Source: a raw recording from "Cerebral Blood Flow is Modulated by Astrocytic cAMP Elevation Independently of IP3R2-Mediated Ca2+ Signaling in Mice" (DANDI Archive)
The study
The authors ask whether a rise in astrocyte cAMP changes the diameter of brain blood vessels, and whether this needs calcium release through the IP3 receptor type 2. Other recordings use a light-activated cyclase, knockouts or whisker stimulation; startle sessions serve as a comparison.

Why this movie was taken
It is one of several startle-session recordings in awake mice, not chosen for what it shows. Female Mlc1-Pink Flamindo mouse, about 16 weeks. Pink Flamindo in astrocytes brightens as cAMP rises. One-photon macroscope view of the cortex from above, spanning both hemispheres; vessels are dark and single cells are not resolved. Left: fluorescence. Right: smoothed change from the first 16 s (mid-grey none, white up to +4.1%, black down to -4.1%). 150 frames, 0.8 s apart, 0 to 119.2 s; each averages 4 raw frames, from an excerpt of a longer recording. Startle times are not stored; one probably falls near 24 s, inferred from jolts in this series. Small sideways shifts were corrected, bleaching was not. Blood volume, movement and bleaching also alter brightness, notably along large venous sinuses. Scale not recorded; the view may be rotated or mirrored.

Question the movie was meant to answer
Does the astrocyte cAMP signal across the cortex change during a startle session, and if so when, where and in which direction?

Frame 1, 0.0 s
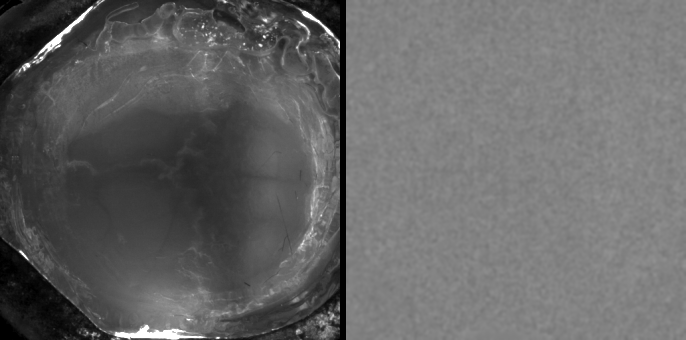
Astrocytes tile the whole mouse cortex, their fine processes wrapping synapses and their endfeet covering blood vessels. Here they carry Pink Flamindo, so the cortical signal pools cAMP across thousands of cells in both hemispheres. From other work, a startle makes locus coeruleus neurons release noradrenaline over the cortex. Noradrenaline can act on astrocyte beta-adrenergic receptors, which through Gs and adenylyl cyclase raise cAMP. In mouse cortex this needs prolonged release and peaks only after 30 to 40 s; abrupt air puffs drove astrocyte calcium, through alpha-1 receptors, without a detectable cAMP rise (PMC6981284). A cAMP rise could promote glycogen breakdown and, the study proposes, alter vessel diameter.

The animal is awake and probably has not yet been startled, and the astrocytes are at their resting cAMP level: the change map is nearly flat, with only fine noise and no region or hemisphere set apart. Because this frame belongs to the reference period, that flatness defines the baseline and gives no absolute cAMP concentration. The two hemispheres are dim and carry fine dark surface vessels. Past a darker zone, probably large venous sinuses, lies paler tissue split by a thin dark midline vessel; this is probably cerebellum rather than cortex, since mouse MLC1 is expressed more strongly there, notably in Bergmann glia (PMC7862579). The brightest signal comes from the window's rim, probably autofluorescent tissue and cement, so it should not be read as high cAMP.

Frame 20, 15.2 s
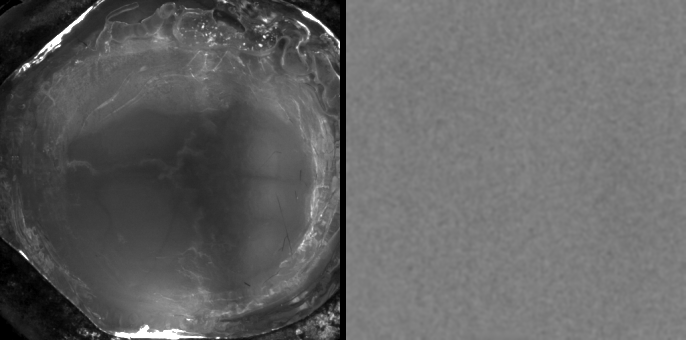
The astrocytes hold a steady resting cAMP level through these 15 s, with adenylyl cyclase production and phosphodiesterase breakdown probably near balance. Pink Flamindo stays close to its reference in both hemispheres, and no patch, wave or vessel-shaped change rises clearly above the frame-to-frame noise. A very slight overall dimming since the start, with a faintly darker area on one side by 15.2 s, is too small to call a fall in cAMP; bleaching or a little more light-absorbing blood could produce it.

Averaging over this same period pulls the map toward zero, but a strong brief surge would still have stood out. So there is no sign of a cortex-wide noradrenaline-driven cAMP response before the probable startle. Small or opposing changes in single astrocytes could be hidden, because each point pools many cells. The cortex therefore enters the probable startle from a quiet baseline.

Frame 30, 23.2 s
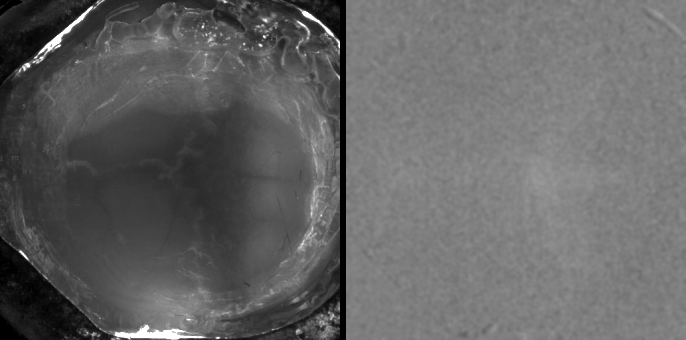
Through 21.6 s the astrocytes stay at their resting cAMP level, with Pink Flamindo flat in both hemispheres. By 23.2 s a faint brightening, well under 1%, appears at the centre of the window. It is strongest at one spot on the probable midline, with weak arms running along that line and away to either side, while most of the cortex barely changes.

That branching pattern suggests large venous sinuses meeting, so the likelier cause is less light-absorbing blood there or slight brain movement, not cAMP synthesis. Paired light and dark edges at the window rim show that the animal also shifted slightly, although weaker ones appeared earlier without this central signal. The onset, within about 1.6 s and close to the probable startle, would be early for a beta-receptor cAMP rise, which should also spread across the astrocyte-filled cortex. A small early cAMP contribution cannot be excluded; persistence and spread would strengthen that case.

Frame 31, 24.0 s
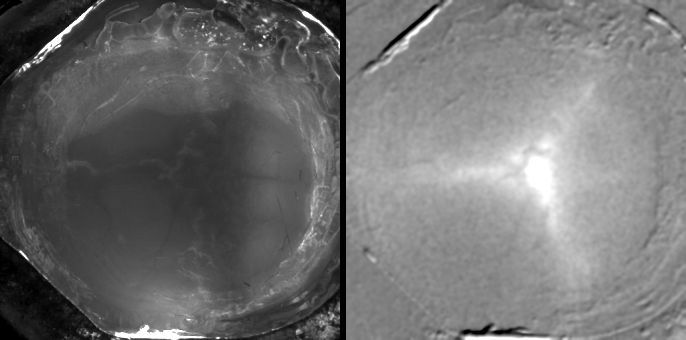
The startle has probably just happened, and blood and tissue seem to respond before astrocyte cAMP does. Within 0.8 s the faint central brightening jumps past the +4.1% limit of the map and resolves into a Y: one arm along the probable midline and two diverging obliquely. This fits the sagittal sinus meeting paired transverse sinuses, and strengthens the earlier reading of a venous source.

The likeliest cause is less light-absorbing blood above the tissue, or displaced sinuses. As a guess, the animal's sudden muscle contraction changes venous pressure or presses the brain against the skull, squeezing blood out. Strong paired light and dark edges at the window rim confirm that it jolted.

Cortex in both hemispheres also brightens weakly, by roughly 1% or less. That could include the first cAMP rise, but receptor-driven synthesis should be slower and not peak along sinuses, so blood or movement explains it equally well. Persistence after the jolt would help separate them.

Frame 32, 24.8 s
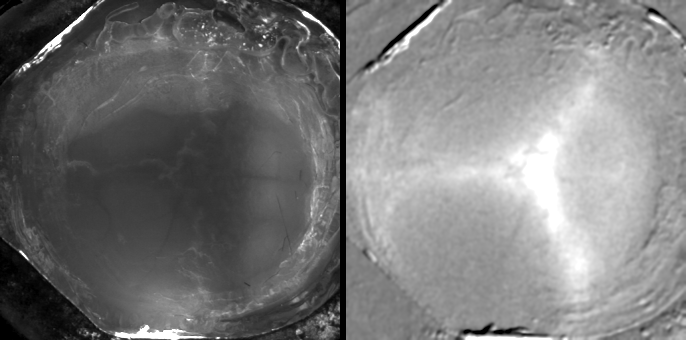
The venous response to the probable startle is still growing. Over 0.8 s the brightening spreads outward from the junction along both oblique arms, nearly reaching the window rim, and one arm now approaches the +4.1% limit for much of its length. The midline arm strengthens less. The rim edges that mark the jolt are only modestly stronger, so sideways displacement alone explains this growth poorly. More likely, the sinuses are holding less light-absorbing blood, although vertical movement or a pressure change could contribute.

Tissue between and beyond the oblique arms doubles its diffuse brightening, to a little over 2%, while cortex beside the midline reaches only about 0.9%. So rapid a rise, locked to the sinuses, is too early for astrocyte cAMP to be the main cause; blood being expelled from the tissue fits better. Since the Y is probably the sinus confluence, this tissue is probably midbrain or cerebellum rather than cortex. A cortex-wide cAMP rise is not yet established.

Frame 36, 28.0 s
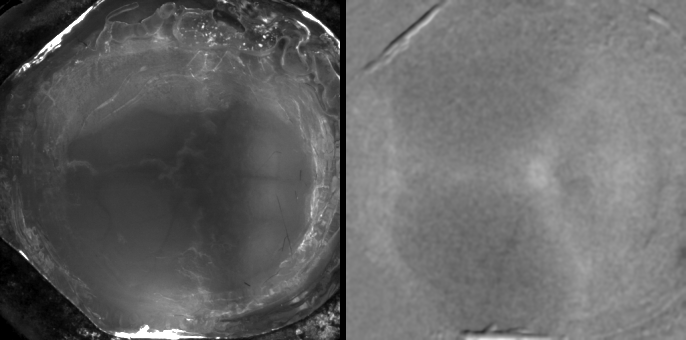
Blood seems to leave the whole exposed brain and then return past its resting level, so the venous flash peaks and collapses while the cortex swings below baseline. At 25.6 s the sinus Y is at its fullest, the tissue between and beyond the oblique arms reaches about 3.5%, and cortex in both hemispheres also brightens by about 1.5%. By 26.4 s all three territories are receding, and by 28.0 s the confluence is near 1%, the arms are only traces and the tissue beyond keeps about 0.7%. A signal that drops this much in about 2.4 s probably reflects blood refilling the vessels, or the brain settling back, rather than phosphodiesterases clearing cAMP. The rim edges stay strong until 27.2 s, after the brightening has begun to fade, so recovery from the jolt probably explains only part of it.

Cortex on both sides of the midline is now darker than at rest, by about 0.4 to 0.5%. Arousal-driven arteriole dilation, adding light-absorbing blood, would fit this timing, but the sensor cannot exclude a small cAMP fall. The early brightening did not persist, which weakens the case that it marked a cAMP rise; a slower rise could still be masked by blood.

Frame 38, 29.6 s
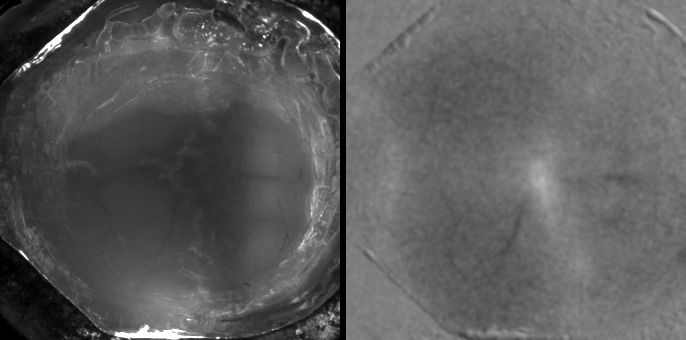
Blood now seems to be filling the cortex and individual surface vessels, which supports the reading that cortical dimming reflects added absorber more than falling astrocyte cAMP. Cortex in both hemispheres deepens from about 0.4% to about 1.1% below baseline within 1.6 s. A curved branch in one hemisphere darkens with it and stands out at 29.6 s with finer branches beside it. A vessel continuing the midline beyond the confluence darkens too. These match vessels visible in the fluorescence and lack an obvious bright partner edge, so widening or more blood explains them better than sideways shift. Whether they are arteries or veins is unclear. Arousal-driven dilation is a plausible cause.

Tissue beyond the confluence loses its remaining brightness and falls to about 0.7% below baseline. The confluence and the start of one oblique arm hold near 0.8% while everything around them dims, so the sinus response has not simply ended. The rim edges changed by 28.8 s, so resettling may contribute. No cortex-wide cAMP rise is visible, though added blood could hide one.

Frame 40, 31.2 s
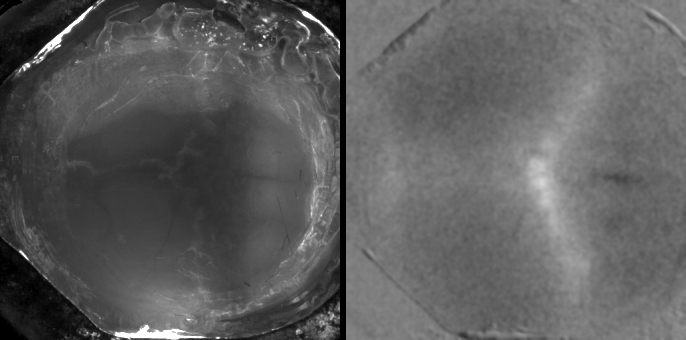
Blood in the venous sinuses is entering a second, slower optical change, while astrocyte cAMP across the cortex still shows no clear rise. Both oblique arms brighten again from the confluence outward through 30.4 and 31.2 s, one more strongly than the other, and the midline arm barely joins. This time the tissue beyond the confluence does not brighten with them but stays about 0.8% below baseline, unlike at 25.6 s, so a general lift or refocusing of the brain explains it less well. As a guess, arousal-driven arterial inflow is now sending better-oxygenated, less light-absorbing blood into the sinuses; reduced sinus volume would look similar. In other awake mice, locomotion raises cortical oxygenation widely (PMC6893036).

The vessel beyond the confluence is darkest at 30.4 s and still dark at 31.2 s, while the curved branch loses more than half its contrast in that last step. The rim edges hardly change, so the branch itself is probably clearing rather than shifting. Cortex in both hemispheres stays about 1% dim, consistent with added blood, though a small cAMP fall remains possible.

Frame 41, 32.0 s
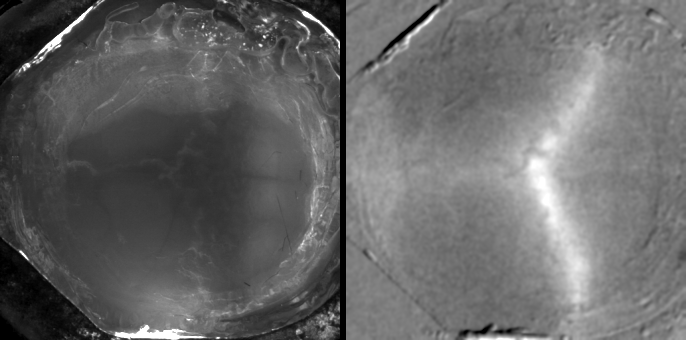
The venous sinuses respond sharply again, probably because the animal has moved a second time on top of a venous clearing already under way. Within 0.8 s both oblique arms brighten along most of their length, one approaching the +4.1% limit near the confluence, while the midline arm stays faint. Strong paired light and dark edges return at the window rim in the same frame, as they did at 24.0 s. Both arms were climbing before this step, so the two causes probably add: better-oxygenated or reduced venous blood beforehand, then a pressure change or muscle contraction displacing more of it. Sinus displacement could contribute to the jump.

The dark vessel beyond the confluence almost disappears in the same step, so movement may have affected it too, although the curved branch had begun to clear earlier. Tissue beyond the confluence rises only to about baseline, and cortex beside the midline stays 0.4 to 0.8% dim in both hemispheres. Eight seconds after the probable startle, Pink Flamindo therefore shows no clear cortex-wide cAMP rise, although blood could still mask a small one.

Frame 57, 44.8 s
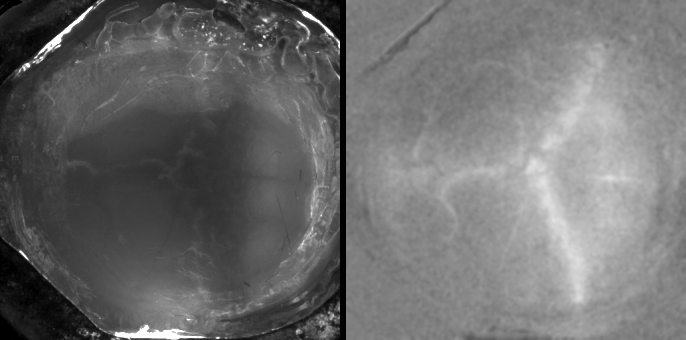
Blood throughout the venous network now holds a sustained, less light-absorbing state, and a slower brightening begins in the tissue alongside it. The jolt's rim edges mostly fade by 34.4 s, yet both oblique sinuses stay bright: they dip by 36 s, recover to a second broad maximum near 43 s and are still at 2 to 2.6% at 44.8 s. The branch and the vessel beyond the confluence that were dark at 30.4 s pass through baseline by about 33 s and become brighter than at rest. A second, longer curved vessel, meeting the midline farther from the confluence, brightens more strongly. Less blood in these vessels or better oxygenation after increased inflow could explain it; brightness alone cannot separate them.

From about 38 s, tissue beyond the confluence brightens from near zero to about 1.8% by 44.8 s. Cortex, midline and sinuses brighten in the same seconds, so blood recovery probably drives part of this. The tissue gains at least twice as much as cortex, however, so a local astrocyte cAMP rise starting some 14 s after the probable startle could contribute. Cortex only recovers from 1.0 and 0.4% below baseline to about baseline, one hemisphere slightly dim, so no cortex-wide cAMP rise is established.

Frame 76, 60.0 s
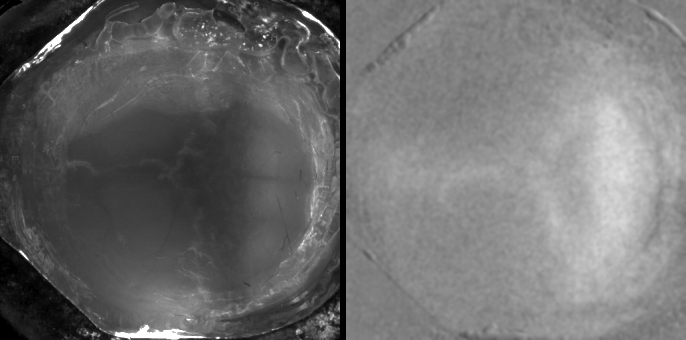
A slow, regional rise in Pink Flamindo now separates from the vessel response, and astrocyte cAMP is a plausible explanation. The oblique sinuses lose most of their contrast by 55 to 60 s, leaving 1.2 to 1.6%, and the curved vessels and the vessel beyond the confluence also fade. Meanwhile, tissue beyond the confluence keeps brightening, from about 1.8 to 2.4%, in a broad band that matches the brightest resting tissue there. The rise is gradual, has no clear wavefront and is not shaped like vessels. It still creeps upward about 36 s after the probable startle.

Noradrenaline acting through beta receptors could produce such lasting cAMP accumulation; in other work, prolonged noradrenaline release took 30 to 40 s to bring astrocyte cAMP to its peak (PMC6981284). If this is cerebellum, Bergmann glia could contribute, but the anatomy is uncertain. Bleaching would dim the signal; slow capillary emptying remains possible.

Cortex beside the midline stays near baseline, with only weak diffuse brightening, about 0.9%, along it. The possible cAMP rise is therefore regional, not cortex-wide.

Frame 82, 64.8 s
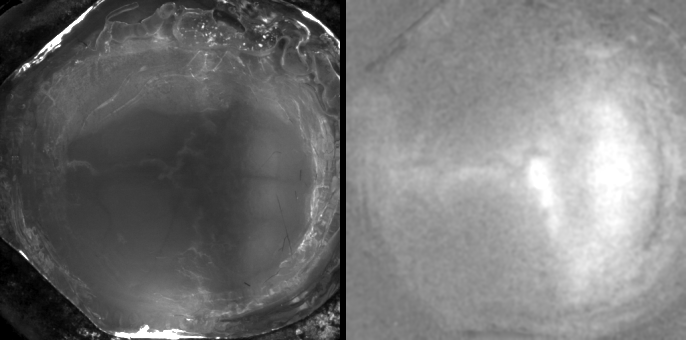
A fast blood or movement response is now riding on the slow regional rise that may reflect astrocyte cAMP. Tissue beyond the confluence holds about 2.5% through 61.6 s, then fluctuates upward and jumps by 64.8 s until its centre nears the +4.1% limit. One oblique sinus re-brightens at 62.4 s, dips, then surges to the limit near the confluence in the same final step, while the other barely joins.

Such a shared step within 0.8 s is too fast and too vessel-linked for cAMP synthesis alone. Less blood in that sinus and the tissue capillaries could explain it. Strong rim edges do not return, but a small dark edge beside the confluence suggests some local displacement, and vertical movement is possible. The slow part still fits cAMP, but this tissue clearly carries a fast non-cAMP signal too.

Cortex beside the midline brightens only slightly, by 0.3 to 0.6%, so a cortex-wide cAMP rise remains unestablished.

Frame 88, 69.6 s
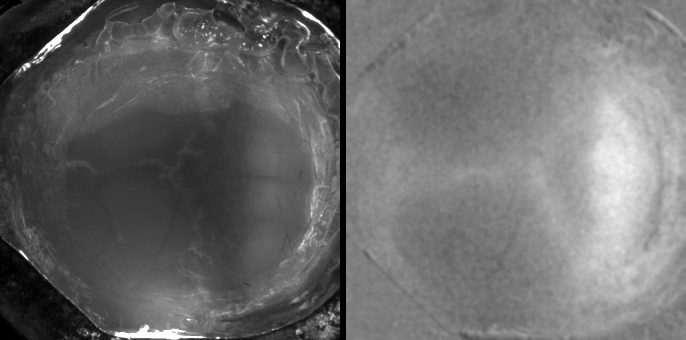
The animal has probably moved or been startled again, and the cortex repeats its earlier sequence of a venous flash followed by dimming. The centre of the tissue beyond the confluence reaches the map limit at 65.6 s and stays there through 68.0 s, while the sinus fades until 67.2 s, so its signal is not simply spill from that vessel. Rim edges return at 67.2 s and are strongest at 68.0 s, marking a jolt, and the sinus flashes again at 68.0 s; both then fade within 1.6 s.

Cortex in both hemispheres darkens from 68.8 s to about 0.4 to 0.5% below baseline by 69.6 s, with faint dark vessel branches in one hemisphere. As after the first jolt, arousal-driven dilation adding light-absorbing blood fits best, though a small cAMP fall is possible.

The tissue beyond the confluence drops quickly to about 3%, still slightly above its level at 60 s. The excess was therefore probably blood or movement, while some of the remainder could be raised astrocyte cAMP.

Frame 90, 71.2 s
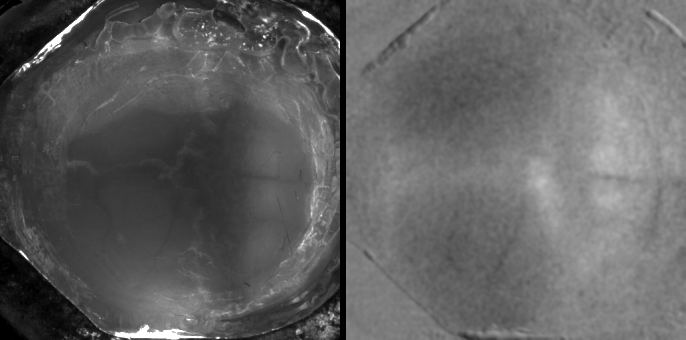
Blood now seems to be filling the cortex and the tissue beyond the confluence, largely erasing the regional Pink Flamindo rise. Within 1.6 s that tissue falls from about 3% to roughly 1%, leaving two weak bright patches either side of the vessel that continues the midline. That vessel darkens progressively through 70.4 and 71.2 s, while cortex in both hemispheres dims to around 1% below baseline. The confluence holds near 1% and stands out, with the start of one oblique sinus, because the tissue around it dims.

This combination repeats the sequence at about 29.6 s, which supports a stereotyped response to movement, probably with arousal-driven dilation adding light-absorbing blood. Rim edges strengthen a little by 71.2 s, so resettling of the brain may contribute.

So rapid a fall is hard to explain by phosphodiesterases clearing cAMP. Either much of the signal left at 69.6 s was also low blood volume or movement, or added blood now masks astrocyte cAMP that is still raised; this fall alone cannot say which.

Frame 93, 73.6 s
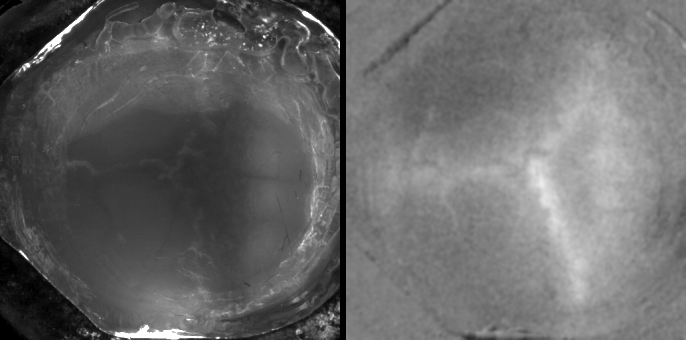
The venous sinuses are entering the slower, less light-absorbing phase that followed the first jolt, while the cortical dimming begins to reverse. Over 2.4 s one oblique sinus brightens progressively from the confluence out toward the window rim, reaching about 2.3%. The midline sinus and the other oblique arm join less strongly, to about 1 and 1.4%, and the longer curved vessel that meets the midline turns brighter than at rest. The rim edges mostly weaken rather than jump, so a new jolt explains this poorly, though slow resettling may contribute.

The delay, about 4 to 6 s after the 68 s jolt, resembles the earlier sequence. Better-oxygenated blood draining after increased inflow, or less sinus blood, would fit; the outward spread would match drainage away from the confluence, but that is a guess.

Cortex in both hemispheres recovers partway toward baseline, one side lagging. Beyond the confluence, the midline vessel loses its darkness and the two tissue patches blend into a diffuse brightening of roughly 1.5%. Raised astrocyte cAMP could contribute there, but nothing new separates it from blood, and no cortex-wide rise appears.

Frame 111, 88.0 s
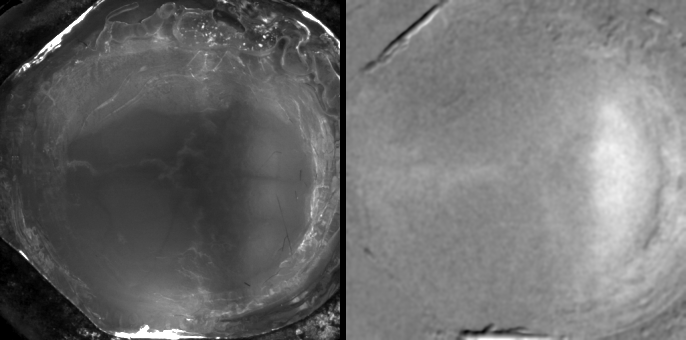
The slow two-stage response is repeating: the venous network clears first, then the tissue beyond the confluence keeps brightening as the veins fade. By 76.0 s all three sinuses, the longer curved vessel, the smaller branch and the vessel continuing the midline are brighter than at rest, as after the first jolt, fitting better-oxygenated or reduced venous blood. Until about 78 s the tissue rises with them, from 1.5 to 2.3%, which recovery from the blood-filled state at 71.2 s could explain. The sinuses then fade over about 10 s, while the tissue continues to about 2.8% by 83 s and holds near that level.

This later divergence, also present from about 45 to 60 s, favours a contribution from cAMP. Noradrenaline-driven synthesis in local astrocytes could build this slowly; slow capillary emptying remains possible.

From 87.2 to 88.0 s strong rim edges signal another movement, yet the sinuses lose their last contrast instead of flashing, so rim motion alone does not produce the venous flash. Cortex in both hemispheres has recovered to about baseline, faintly brighter along the midline, with no cortex-wide cAMP rise.

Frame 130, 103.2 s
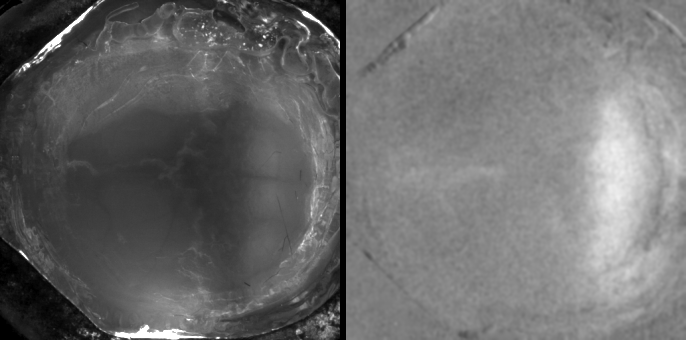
The tissue beyond the confluence regains its raised Pink Flamindo signal after another blood-related dip, as expected if local astrocytes keep cAMP elevated beneath faster vascular changes. After the 88.0 s movement it holds about 2.9% at 89.6 s, falls to roughly 2% at 92.8 s as the vessel continuing the midline darkens across it, then returns by 98.4 s to nearly 3% and stays there.

The confluence flickers up by about 0.6% at 90.4 s without rim edges, and both hemispheres dim, one to about 0.75% and the other to about 0.35% below baseline at 92.8 s. The oblique sinuses and the longer curved vessel then brighten faintly at about 96 to 99 s. This looks like a weak version of the earlier sequence, probably a brief blood increase followed by venous clearing.

Ongoing adenylyl cyclase activity could sustain the plateau, and bleaching should lower it rather than create it. Lasting capillary emptying remains possible. Cortex beside the midline returns near baseline, faintly brighter only along it, so the possible cAMP rise remains regional.

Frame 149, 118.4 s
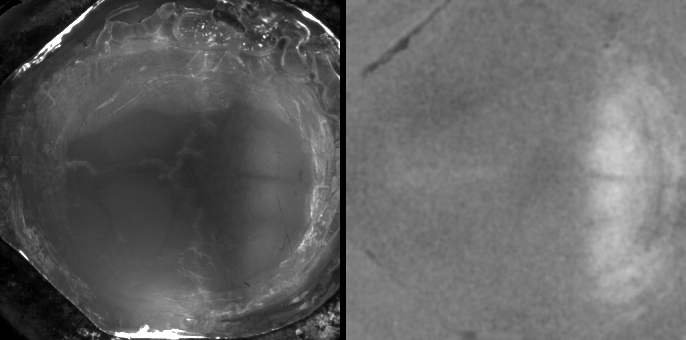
Blood is again filling vessels around the confluence, and the regional Pink Flamindo rise weakens in two steps. The vessel continuing the midline darkens across the bright tissue by 108 s while that tissue falls from about 2.8 to 2.2%; both partly recover, the tissue to 2.4% by 113.6 s. At 115.2 s strong rim edges mark another movement, and over the next 3 s the vessel darkens further, a fainter parallel vessel shows beside it, and the tissue drops to about 1.8%. The confluence falls below baseline from 114.4 s, by about 0.6% at the end, with no venous flash.

Cortex in both hemispheres dims together with the tissue after this movement, to about 0.7 and 0.35% below baseline, and the faint midline brightening fades. As after the earlier jolts, added blood explains the last step best; phosphodiesterases clearing astrocyte cAMP, or bleaching, could underlie part of the overall decline.

Across the session, fast signals follow blood and movement. A slow, possible but unproven cAMP rise stays regional, in tissue that is probably not cortex; no cortex-wide rise is established.

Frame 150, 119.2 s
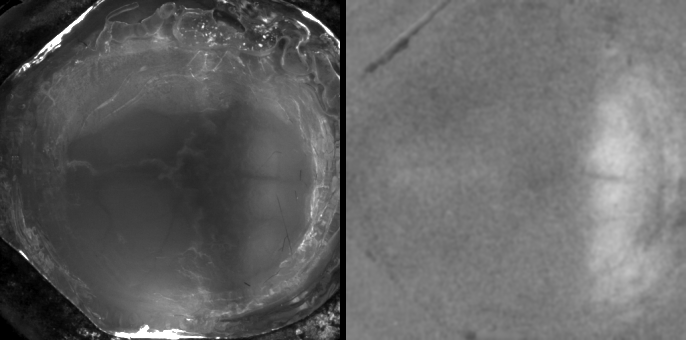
The astrocytes and vessels show no clear new response in this last 0.8 s. Tissue beyond the confluence still holds Pink Flamindo at roughly 1.8% above rest, and the vessel continuing the midline still crosses it as a dark line. Cortex in both hemispheres stays slightly dim, and all regions change by less than 0.2% from 118.4 s. A slightly altered rim edge suggests only a minor shift of the animal.

The regional signal therefore ends the movie still raised, more than 90 s after the probable startle, about 51 s after the 68 s jolt and 4 s after the last one, whose blood filling is probably still lowering it. Continued cAMP synthesis that outpaces phosphodiesterase breakdown in local astrocytes could explain this, but lasting capillary emptying could too. Because the recording stops before full recovery, it cannot show how long the rise lasts. The cortex beside the midline never shows a clear sustained rise, although added blood could have hidden a small one.

